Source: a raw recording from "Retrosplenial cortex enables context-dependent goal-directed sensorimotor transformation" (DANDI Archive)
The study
Thirsty head-fixed mice lick for water within 1 s of a 3 ms deflection of one whisker, rewarded only during one of two background noises, which alternate every 20 trials; licking after a 10 ms tone is always rewarded. The authors ask how context changes the flow of cortical activity from sensation to movement.

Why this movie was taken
It is one of many sessions, not chosen for what it shows. Awake mouse PB173, left dorsal cortex through the cleared skull, widefield jRGECO1a (mouse line inferred); brighter means more population calcium, but blood volume and movement also alter brightness. One dF/F panel, each pixel's 25th percentile subtracted, -3.6% (black) to +11.0% (white); no haemodynamic, motion or bleaching correction. Anterior right, lateral up, midline at bottom; top right corner is outside the brain. Single cells are not resolved. 200 frames, 0-29.85 s, 0.15 s apart, each averaging 15 raw frames; pixels 27.8 µm, enlarged 2x. Pink noise, whisker not rewarded. Whisker deflection 2.9 s, first lick about 3.2 s, no water; no-stimulus trials 11.4 and 19.6 s (no lick response) and 29.2 s (lick after the clip). Other movements are not listed. Approximate atlas positions (x, y, %): whisker S1 (36,42), whisker S2 (34,26), tongue/jaw S1 (61,41), tongue/jaw M1 (74,52), whisker M1/M2 (70,81), retrosplenial (43,90).

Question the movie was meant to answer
Does cortical fluorescence change around the unrewarded whisker deflection, licking and no-stimulus trials, and if so where and when?

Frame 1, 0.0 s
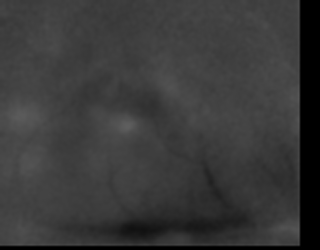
The left dorsal cortex of an awake, thirsty mouse is close to its quiet baseline, about 3 s before the whisker deflection. Most of the sheet sits near its own 25th-percentile level, with no region strongly active. A small, weak focus lies just anteromedial to the whisker S1 reference point, and a fainter one lies far posteriorly, probably in visual areas; these could be spontaneous activity or input from unlisted whisking. Tissue along the midline, near retrosplenial cortex, and a branching surface vessel are below baseline. Because blood absorbs light and is uncorrected here, that darkness may be vascular rather than reduced firing.

jRGECO1a brightens when spiking and synaptic input raise neuronal calcium, so each pixel pools many cells and their neuropil. From other work, a whisker deflection reaches S1 through brainstem and thalamus within roughly 10 ms, then S2 and whisker motor cortex; tongue and jaw areas engage around licking. Those steps are faster than one 0.15 s frame, so their order may blur.

Pink noise marks the whisker as unrewarded, yet this mouse will lick. The test is whether the touch evokes a sensory response, and whether activity spreads to motor areas with that lick but not on no-stimulus trials.

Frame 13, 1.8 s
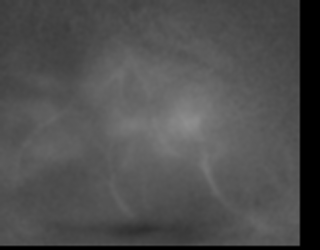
The sensorimotor cortex shifts from brief local activity to a broad rise about 1 s before the whisker deflection, so neither the touch nor the first lick, later still, can have caused it. Up to 1.2 s, weak patches came and went, at whisker S1, then posterolaterally, then just anterior to whisker S1. By 1.5 s a wide sheet including whisker S1 brightened together, and by 1.8 s it peaked just medial to the tongue/jaw S1 point, with a weaker band posterior to it.

That position is probably forelimb S1, with hindlimb or trunk S1 behind, so a spontaneous limb or body movement, with sensory feedback and arousal, is a good guess; no movement record confirms it. Mouth movement remains possible.

Surface vessels also switched from darker to brighter than baseline, and the midline darkness eased. Blood-volume change or brain motion therefore probably adds to the diffuse rise, but explains the compact focus less well. The touch will arrive on a shifting baseline.

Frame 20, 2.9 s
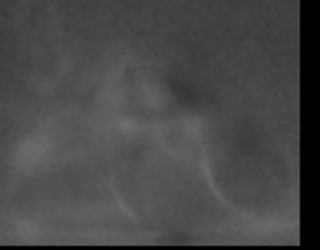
Sensorimotor cortex finishes a spontaneous burst and quiets as the deflection arrives, so the touch lands on a falling baseline. By 2.1 s activity had spread into whisker S1 and just anterior to it, about 0.8 s before the stimulus. That patch faded and briefly returned, slightly more laterally, at 2.7 s, while the focus medial to tongue/jaw S1 stayed active until 2.7 s. Such flickering suggests repeated self-generated whisker and limb movement, though none is documented.

Mouth cortex drops most. Tongue/jaw S1 falls from +3.5% at 2.6 s to baseline by 2.9 s, and tongue/jaw M1 falls with it. In mice trained to lick after a whisker cue, touch briefly suppresses this orofacial territory (PMC8285666). Here the fall had begun by 2.7 s, before the touch, so withdrawn input or a spontaneous pause must explain its start; the touch may have deepened it.

Only weak spots remain around whisker S1, with a posterior patch, probably visual cortex. No distinct whisker-evoked response is visible yet; this frame may catch only its beginning. Midline cortex near retrosplenial has lost most of its earlier darkness, which could be neural or vascular.

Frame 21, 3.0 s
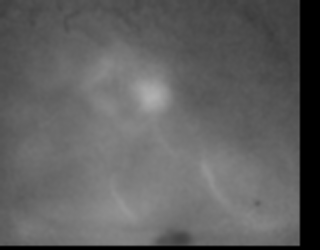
Somatosensory cortex flares within one 0.15 s step of the touch, but its strongest activity lies outside the expected whisker site. Probable snout S1, about 0.5 mm anterior to the whisker S1 point, jumps by about 4.5 points, and medial frontal cortex between the tongue/jaw M1 and whisker M1/M2 points rises with it. A smaller focus stands at the whisker S2 point, up 2.9 points against 1.6 for the whole sheet, with a weak arc just posterior to whisker S1.

In other mice recorded in this task, the same touch lights the whisker S1 point, usually with S2, at this moment. The S2 focus and arc are therefore the best candidates for thalamic and relayed whisker input. The snout focus more probably reflects self-generated facial movement or early mouth movement, since the same site was active before the touch, although the touch may contribute.

Tongue/jaw S1 and M1 climb out of their trough without a distinct focus. Because the first lick is about 0.2 s away, the diffuse medial rise could be arousal or movement preparation. A touch-evoked blood-flow rise would normally be slower, but brain motion could add to the diffuse part, since lateral surface vessels became sharper.

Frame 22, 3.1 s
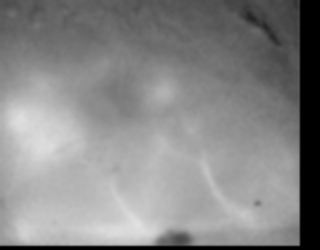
Activity spreads from a local sensory response to much of the dorsal cortex within one frame, around the first lick. The mean signal over the sheet doubles. The snout S1 site of 3.0 s stops rising and loses contrast, while a smaller focus emerges 0.1–0.2 mm farther anterior, toward tongue/jaw S1. This looks like a handover between neighbouring face territories more than one spot fading. Tissue at the whisker S1 point lags its surroundings.

The largest rise is now posterior, to about +9%, probably in primary and higher visual areas, with a bright midline band including retrosplenial cortex. In another session of this mouse, a posterior and midline surge also followed both touches that led to licking, but not one without a lick response. That favours licking with its associated movement and arousal over the touch itself; an eye movement remains possible.

Frontal cortex, including tongue/jaw M1, brightens without a distinct motor focus. Since this frame may include the lick, preparation, execution and feedback cannot be separated. Vessels sharpen, notably a dark anterolateral one, so brain motion probably contributes to the diffuse rise, but explains the broad posterior patch less well.

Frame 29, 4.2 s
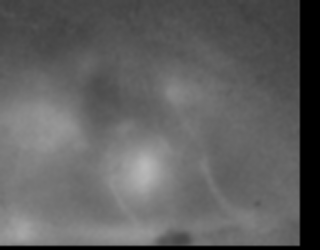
The mouse's cortex moves from the broad lick-time surge into separate somatosensory foci, as expected if body movement continues without reward. The small S1 focus posterior to the tongue/jaw point peaks at +8.4% at 3.3 s, just after the first lick, stays above +7% to 3.6 s and then weakens. It is probably lip, tongue or jaw feedback.

A brief, weaker spot near forelimb S1 appears at 3.3 s. A larger focus farther posteromedial, probably hindlimb S1, emerges by 3.5 s, is strongest at about 3.8–4.1 s and starts fading by 4.2 s, suggesting a limb or postural movement; none is recorded. Both the mouth and hindlimb foci also followed licked touches in another session of this mouse, so they probably belong to a repeated lick-related movement.

Whisker S1 stays darker than its surroundings, through declining input, inhibition or blood-volume change. Visual cortex fades, with a slight rebound at 4.2 s, while the retrosplenial band holds a plateau to about 3.8 s, then falls. Frontal cortex dims without a tongue/jaw M1 focus. The anterolateral vessel loses contrast after 3.6 s, so easing brain motion may contribute to the global decline, but not to the local foci.

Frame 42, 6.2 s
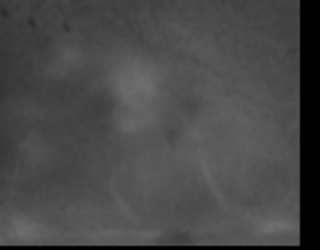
Posterior and medial cortex quiets while lateral somatosensory cortex is re-engaged twice, probably by continuing facial, whisker or mouth movement. The probable hindlimb focus and visual patch collapse between 4.2 and 4.5 s, fast enough to suggest that their input stopped and calcium cleared. By 5.1 s activity gathers between the whisker S1 and tongue/jaw S1 points, with a smaller focus just medial to tongue/jaw S1. It weakens by 5.6 s, flares more compactly at 5.8 s and fades by 6.2 s.

No deflection was delivered here, yet roughly the same site lit up at 3.0 s. That weakens the case that the earlier flare was purely touch-evoked; self-generated snout or whisker input can apparently drive this site too.

Tongue/jaw M1 forms no distinct focus. A small anterior midline signal appears by 5.6 s and persists, either medial frontal activity or a vascular signal. Delayed blood inflow may deepen the overall dimming, while vessel-edge changes suggest some brain motion.

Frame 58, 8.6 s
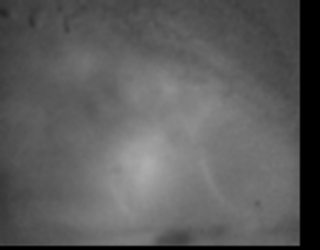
The somatosensory cortex cycles through separate body zones without any task event, then enters a broader surge, probably through self-generated movement and arousal. At 6.6 s activity favours probable forelimb S1, while posterior, probably visual, cortex falls sharply. By 6.9 s that posterior region has brightened. Such a fast local reversal suggests a brief loss of firing, by inhibition or withdrawn input, then re-engagement; blood volume alone usually changes more slowly.

By 7.8 s the visual patch has faded, and a compact spot lights almost at the whisker S1 point, together with a round focus in probable hindlimb S1. At 8.1 s activity favours the snout site and tissue just medial to tongue/jaw S1. By 8.6 s the hindlimb area dominates, with a rise across lateral S1 and frontal cortex, but no separate tongue/jaw M1 focus.

The hindlimb site's return supports the earlier idea of postural movement, though none is recorded. It also shows that this site can activate without a whisker deflection. Brain motion or blood-volume change may add to the diffuse rise.

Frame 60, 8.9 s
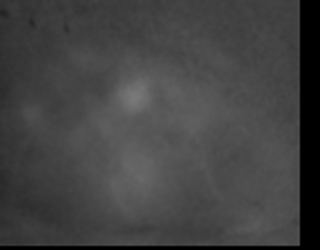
The broad surge ends within 0.3 s, and somatosensory activity narrows to a compact S1 patch between the whisker and tongue/jaw points. The probable hindlimb focus loses most of its brightness by 8.7 s, as frontal and posterior cortex also dim. Withdrawn input and calcium clearance probably explain much of this. However, such a global drop, with the midline dark patch and bright vessel edges fading by 8.9 s, suggests that brain motion or blood-volume change is easing too.

At 8.7 s lateral S1 holds two small spots. By 8.9 s the anterior one, nearer tongue/jaw S1, has faded, while the posterior one, nearer whisker S1, strengthens against the falling background. That opposite change favours local input, perhaps from whiskers or snout during self-generated movement. A small far-posterior focus, probably visual cortex, also stands out.

No deflection occurs here, so this again shows that this part of S1 can activate without the task's touch. Tongue/jaw M1 still forms no focus.

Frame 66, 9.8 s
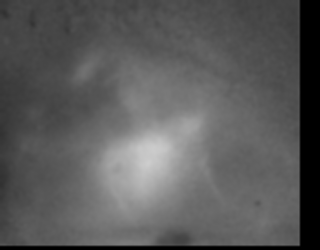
Somatosensory activity shifts from the snout or whisker zone to probable limb S1, with no task event; the next no-stimulus trial is 1.6 s away. The snout patch strengthens at 9.0 s, while tissue medial to tongue/jaw S1, probably forelimb S1, brightens weakly. Probable hindlimb S1 flares from 9.2 s and reaches a first peak near +7% at 9.3 s as the snout patch fades. It dips with its surroundings at 9.4 s, then grows into a broader and slightly stronger focus by 9.6–9.8 s, joined to the forelimb spot. A spontaneous postural or limb movement beginning with the face would explain this, but none is recorded.

Lateral visual cortex slides from about +1% at 8.7 s to −2% at 9.2 s, then climbs back to baseline by 9.6 s. A fall over about 0.5 s is slow enough for calcium to clear after input weakens, so a blink, an eye movement or a local pause in firing are all possible.

A streak near whisker S2 may be S2 or auditory activity. The midline dark patch suggests vascular change or brain motion. Tongue/jaw M1 still forms no focus.

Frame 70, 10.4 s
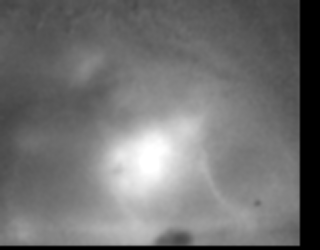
Probable hindlimb S1 pauses and then produces its strongest burst so far, 1 s before the no-stimulus trial. Its signal sinks from about +7.4% at 9.8 s to +5.3% at 10.1 s, leaving the snout or whisker patch between the whisker S1 and tongue/jaw S1 points briefly more visible. That patch itself barely changes, staying near +3.5–4%. The hindlimb core then doubles within 0.3 s to the +11% display ceiling, which hides its true peak, and probable forelimb S1 rises with it to about +7%.

So limb cortex swings by many points beside a nearly steady face zone. That contrast favours local neural input over a shared blood or motion signal, and fits renewed limb movement with sensory feedback, though none is recorded.

Retrosplenial cortex and a small far-posterior medial site also brighten by 10.4 s, perhaps through arousal, and the rest of the sheet rises more weakly. A sharpening vessel edge and the darkening midline patch suggest motion or blood volume contributes there. Tongue/jaw M1 still forms no focus.

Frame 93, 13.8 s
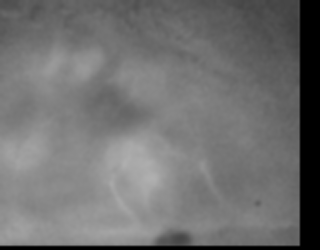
Probable limb S1 sustains its strongest activity for about 2.5 s, then quiets, as expected from a bout of stepping or struggling, though none is recorded. The hindlimb core and forelimb area merge at the display ceiling by 10.5 s, almost 1 s before the 11.4 s no-stimulus trial, so that trial did not start the burst. The forelimb part declines by 11.7 s while the hindlimb core stays near +10%, rebounds at 12.0 and 12.6 s and fades by 13.8 s. The trial evokes no distinct new focus, and tongue/jaw M1 forms none, consistent with no lick response.

Whisker S1 stays below its surroundings, perhaps through inhibition or reduced input. Posterior cortex, probably visual, brightens broadly to about +7% at 11.1 s and weakens. At 13.5 s, as the limb signal subsides, it brightens broadly again together with small snout and mouth S1 foci, perhaps a facial or eye movement late in the bout. By 13.8 s only a smaller posterior patch and two spots near S2 or auditory cortex remain.

The midline band and two surface vessels brighten after the focus and fade later, so brain motion or slower blood-volume change probably contributes there and to the broad signal.

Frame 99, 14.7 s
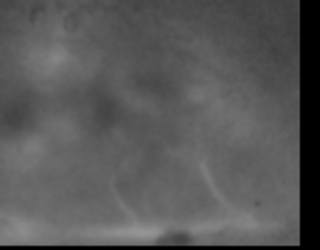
The limb-dominated bout winds down, with activity passing briefly through the face zone before most of somatosensory cortex quiets. As the probable hindlimb core fades from 13.8 s, the snout or whisker patch brightens at 14.1 s and is almost gone by 14.4 s. A smaller focus then holds in the lateral part of the hindlimb zone until 14.4 s and disappears by 14.7 s, as if the last limb feedback had stopped and calcium were clearing.

Faint tissue near tongue/jaw S1, and anterior to tongue/jaw M1, outlasts this decline; slight mouth movement is possible, but there is no compact motor focus. Of the two posterolateral spots, the posterior one strengthens to 14.6 s while the anterior fades, against a falling background. This favours local auditory or lateral visual activity, without a listed stimulus. Far-posterior visual cortex darkens locally.

The midline and anterior vessel stay bright as the foci vanish, supporting a slower vascular or motion contribution there.

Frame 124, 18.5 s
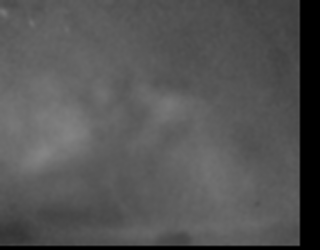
Somatosensory cortex passes from face to limb and back to face before visual cortex abruptly loses activity. At 15.9 s the snout zone flares with two posterior foci. By 16.2 s activity has moved to probable hindlimb S1, near +4.7%, which fades by 16.5 s as the snout zone and tongue/jaw S1 rise again to about +4.4% at 16.8 s. Only then, within one frame, a large posterior territory, probably primary and higher visual cortex, falls from +2.7 to −1.1%, reaching −2.3% at 17.2–17.3 s. It recovers by 17.9 s and is broadly active by 18.5 s.

A grimace or blink that stirs the face and then cuts visual drive would fit that order, though neither is recorded; inhibition is the alternative. A vessel inside the dark area stays lighter than the tissue around it, which favours falling indicator signal over a simple shadow.

The face activity shrinks to a spot medial to tongue/jaw S1 by 17.9 s. At 18.0 and again at 18.3 s, tongue/jaw S1 and tissue near tongue/jaw M1 dip together, a sign that mouth sensory and motor areas share input. The midline brightness largely fades by 16.5 s, while far-posterior midline tissue ends dark, perhaps from vascular change or motion.

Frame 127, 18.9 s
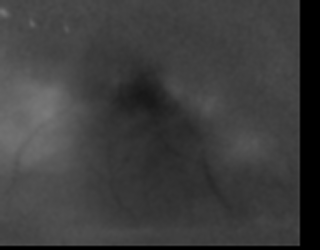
Face and mouth cortex falls silent before limb cortex does, so the sheet shuts down in sequence while visual cortex stays active. By 18.6 s a dark band runs from lateral face S1 through tongue/jaw S1 to tissue just anterior to tongue/jaw M1, while medial tissue stays bright with a small spot in probable hindlimb S1. By 18.8 s the deepest drop is in the snout zone; by 18.9 s limb S1 and medial frontal cortex have dimmed too.

The mouth regions then reverse: weak foci appear just anterior to tongue/jaw S1 and at the formerly dark site anterior to tongue/jaw M1. Such paired falling and rising suggests linked sensory and motor areas, perhaps a pause and restart of mouth movement, though none is recorded. Withdrawn input or inhibition would fit. This is the first separate focus near tongue/jaw M1, 0.7 s before the no-stimulus trial.

Vessels sharpen by 18.9 s, so brain motion or blood volume may deepen the medial dimming, but not this local reversal.

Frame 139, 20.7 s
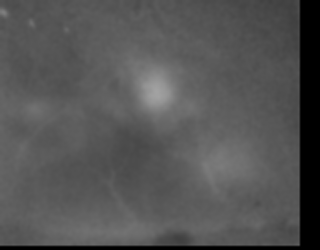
Facial sensory and frontal cortex now switch on and off in matched pairs, as expected if corresponding S1 and motor territories share input. At 19.2 s tongue/jaw S1 and the site just anterior to tongue/jaw M1 strengthen together while the snout zone stays dim. Both darken from 19.5 s, as activity moves back toward whisker S1, and bottom out together near −2% at 19.7 s. The drop then shifts along both maps: by 19.8 s the snout zone darkens with a medial frontal site between the tongue/jaw M1 and whisker M1/M2 points. These two brighten by 20.1 s, weaken at 20.3 s and climb to about +5% and +3% by 20.7 s.

This displacement suggests a topographic map of S1–motor partners, mouth with tongue/jaw M1 and snout with a more medial site. Whisker S1 and M1 are strongly interconnected in the mouse (PMC6331430); alternating mouth and snout movement is a guess.

The mouth pair was already dark just before the 19.6 s no-stimulus trial and had paired earlier, so that trial probably did not cause the drop that spans it. Visual cortex falls quiet by 19.5 s. Surface vessels turn from dark to bright by 20.7 s, so blood volume or motion probably adds to the diffuse rise.

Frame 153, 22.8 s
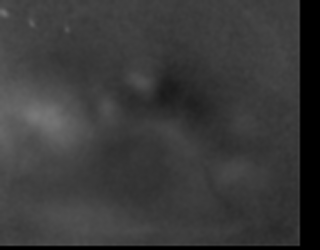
Face and mouth cortex now flips between flares and silences within one or two frames, at sites that keep changing. By 21.0 s a dark band covers tongue/jaw S1 and tissue anterior to tongue/jaw M1 while the snout focus weakens. One frame later tongue/jaw S1 flares to +4.3%. Activity returns to the snout zone by 21.6 s, and that zone flares again at 21.9 and 22.2 s. Between those flares, at 22.1 s, a strip from between the whisker S1 and snout zones through probable hindlimb or trunk S1 toward retrosplenial cortex goes dark. It recovers as tongue/jaw S1 and its frontal partner drop together at 22.4–22.7 s. By 22.8 s the frontal part largely recovers, while the S1 part shifts toward the snout zone.

In quiet mice, cortical neurons show large fluctuations below 10 Hz, and states can change locally and in step across linked somatosensory and motor areas (PMC6331430). Local down states are therefore plausible, here and as an alternative to the blink I proposed earlier. Repeated facial movements would also produce alternating flares, and frames this long cannot show their rhythm.

Visual cortex stays active meanwhile, so shared dimming cannot explain everything, although the fading midline and vessel brightness suggests that blood volume or motion lowers the overall level.

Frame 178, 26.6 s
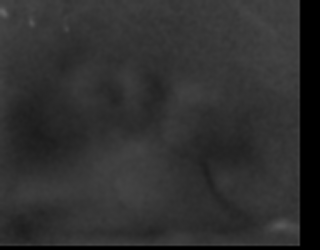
Face and mouth cortex now swings between synchronous activity and near-silence, ending in the deepest drop so far. At 23.4 s the snout zone, tongue/jaw S1 and frontal tissue near tongue/jaw M1 are active together. All three are dark by 24.0 s and rebound by 24.6 s, and tongue/jaw S1 peaks near +5.7% at 24.8 s. It is back at baseline one frame later. At 25.4 s a dark band covers the mouth S1–frontal territory. At 25.5 s it lifts while whisker S1 darkens instead. By 25.8 s the mouth territory is silent again and visual cortex falls with it, to about −3%, while the snout zone stays active. By 25.9 s the mouth–frontal silence reaches the display floor over a large area, hiding its true depth. Most recovers by 26.6 s, leaving visual cortex dim.

Local down states shared by linked sensory and motor areas fit these swings; inhibition or withdrawn facial input could also contribute. Their speed is a caution. jRGECO1a takes about 0.4 s to lose half its signal after a stimulus in mouse V1 (PMC4846379), so the steepest falls may include some motion or a collapse of ongoing activity. The local borders still argue against blood volume as the main cause. No listed event coincides, so such spontaneous swings could obscure task responses.

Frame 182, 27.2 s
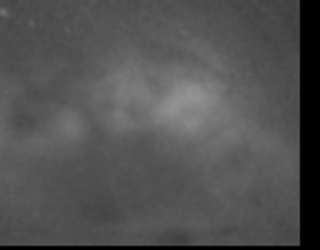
Mouth somatosensory cortex leads the recovery from the deep quiet spell, then neighbouring face cortex joins. A weak patch at tongue/jaw S1 at 26.7 s becomes a compact focus by 26.9 s and peaks at 27.0 s, while the snout zone just posterior to it stays dark. By 27.2 s the focus has spread and its peak has dimmed, as the snout zone and whisker S1 brighten.

This order suggests sensory input from a mouth movement, then wider facial input or spread through local connections; rebound firing after a down state is the alternative. A fainter band reaches toward and beyond tongue/jaw M1, supporting the sensory–motor pairing, but forms no separate focus. A lick is possible, though none is listed here and the no-stimulus trial is 2 s away.

A smaller posterior spot, probably higher visual cortex, brightens in parallel. The anterior dark vessel and bright midline spot vanish by 27.2 s, so motion or blood volume probably adds to the diffuse rise, but explains the mouth focus poorly.

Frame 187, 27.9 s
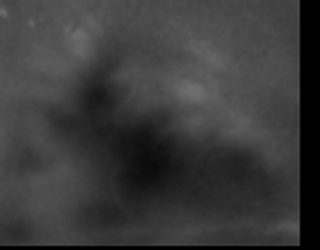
Limb and whisker cortex now fall silent while mouth cortex re-engages, so pausing and active territories sit side by side. The mouth focus at tongue/jaw S1 fades by 27.4 s, outlasted by the snout zone, as tissue just anteromedial to tongue/jaw M1 darkens. By 27.6 s posterior, probably visual, cortex and probable hindlimb S1 drop together. Tongue/jaw S1 then rebounds to +2.6% by 27.8 s, with a band running past tongue/jaw M1, and partly fades by 27.9 s.

The posterior drop recovers while hindlimb S1 keeps sinking, to nearly −3% by 27.9 s, and whisker S1 begins to darken. Because hindlimb and posterior cortex fell in the same frame, this looks more like separate territories entering silence at different times than a single wave crossing the cortex. The silence also reaches medial frontal cortex between the tongue/jaw M1 and whisker M1/M2 points. Both the paired mouth rebound and the matching whisker S1 and medial frontal fall fit sensory–motor coupling; withdrawn body input is an alternative.

A posterolateral spot, perhaps auditory cortex, brightens. Frontal vessels become visible and then fade, so motion or blood volume may contribute, but a shared change cannot explain these opposite shifts.

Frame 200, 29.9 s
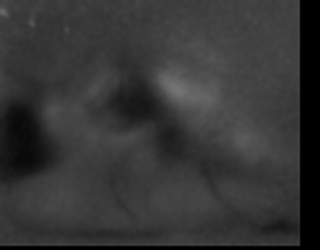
Face and limb S1 fall into one large silence, from which mouth cortex twice re-engages before a lick due just after the clip. By 28.2–28.4 s whisker S1, the snout zone and hindlimb S1 sit at the display floor, hiding the true depth, with a separate drop anteromedial to tongue/jaw M1. Tongue/jaw S1 and frontal tissue rebound together to almost +4% at 28.7 s, fall to about −3.5% by 29.0 s, partly recover at 29.1 s and fall again at 29.3 s. Limb S1 recovers by 29.3 s. From 29.7 s the mouth pair brightens once more, to +1.8% in tongue/jaw S1 at the end, while the snout zone and now visual cortex stay dark.

Local down states ended by renewed firing fit this best; withdrawn input is possible. Posterior cortex is the last to go dark and is still so at the end.

The second mouth drop falls at the 29.2 s no-stimulus trial, but an equally deep one came 0.2 s before it, so the trial cannot be credited. The final pairing could be lick preparation or early mouth movement, yet it is weaker than the rebound at 28.7 s, before the trial. Vessels and midline darken, so blood volume or motion may contribute.

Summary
The dorsal cortex of this awake mouse kept switching between body zones, and most of that activity was unrelated to listed events. Thalamic input and links between S1 and motor cortex probably drive the foci; jRGECO1a reports pooled spiking and synaptic calcium.

From near baseline at 0.0 s, sensorimotor cortex rose at 1.5–1.8 s, before any stimulus. Just after the deflection, at 3.0 s, a focus flared in probable snout S1, with a smaller one at whisker S2. Posterior and midline cortex surged at 3.1 s, around the lick, followed by mouth S1 (peak 3.3 s) and probable hindlimb S1 (about 3.8–4.1 s). Face and limb zones then took turns, culminating in a probable hindlimb–forelimb burst at the display ceiling (10.4–12.6 s), as expected from body movement, though none is recorded.

After 18 s, brief silences and flares dominated face and mouth cortex, with large silences at 25.9 and 28.2–29.4 s. Matched S1 and frontal sites fell and recovered together, resembling local down states or repeated face movements. Vessels changed from dark to bright and back, as they also do in a calcium-insensitive tdTomato mouse, which showed broad shading but no compact body-map foci. Blood volume or motion thus explains vessels and some diffuse change better than the local foci.

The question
Partly. Fluorescence changed around the deflection and lick: snout S1 and whisker S2 at 3.0 s, much of dorsal cortex at 3.1 s, then mouth S1 from 3.1 to 3.6 s. The best candidate touch response is the small S2 focus with a weak arc beside whisker S1. In three other mice the touch lit whisker S1, usually with S2, whereas the strong focus here lay about 0.5 mm anterior to whisker S1 and flared again without a deflection (5.8 s). The posterior surge and hindlimb focus also followed two licked touches, but not an unlicked one, in another session of this mouse, so they are probably linked to licking. Tongue/jaw S1 and M1 dipped at the touch, as in trained mice elsewhere (PMC8285666), but the dip began before it. Touch and lick are two frames apart, so one trial cannot assign causes. Tongue/jaw M1 formed no distinct focus around this lick.

Neither the 11.4 nor the 19.6 s no-stimulus trial evoked a clear response. The mouth drop at 19.7 s had begun before the trial. At 29.2 s mouth cortex fell, then brightened by 29.9 s before the lick, but an equal drop and a larger rebound came just before that trial. Context cannot be tested with one noise.

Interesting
1. S1 and motor cortex were coupled as a map. Tongue/jaw S1 moved with tongue/jaw M1 throughout (correlation about 0.7 from 4.5 to 18 s, 0.9 afterwards). After 18 s the snout zone moved with a medial frontal site (0.7), and whisker S1, more weakly (0.4–0.5), with cortex near whisker M1/M2. Linked S1 and motor areas are known to share state changes (PMC6331430). Confidence: high in the mouth pairing, moderate in the rest, low to moderate that down states cause it. Test: paired silicon-probe recordings with face video, then silence one partner.

2. Visual cortex dropped briefly (6.5, 9.2, 17.0, 25.8 s) and was dark again from 29.1 s. At 17.0 s face cortex rose first. Blinks, eye movements or local down states could explain this. Confidence: high in the drops, low in the cause. Test: pupil and eyelid video, darkness, and a calcium-independent reflectance channel.

3. Whisker S1 stayed darker than its surroundings while limb S1 was strongly active (4.2, 10.4–12.6 s). Inhibition between body zones is possible, as is reduced whisker input or vascular shading. Confidence: low to moderate. Test: whisker and limb tracking, haemodynamic correction, and imaging of inhibitory neurons.

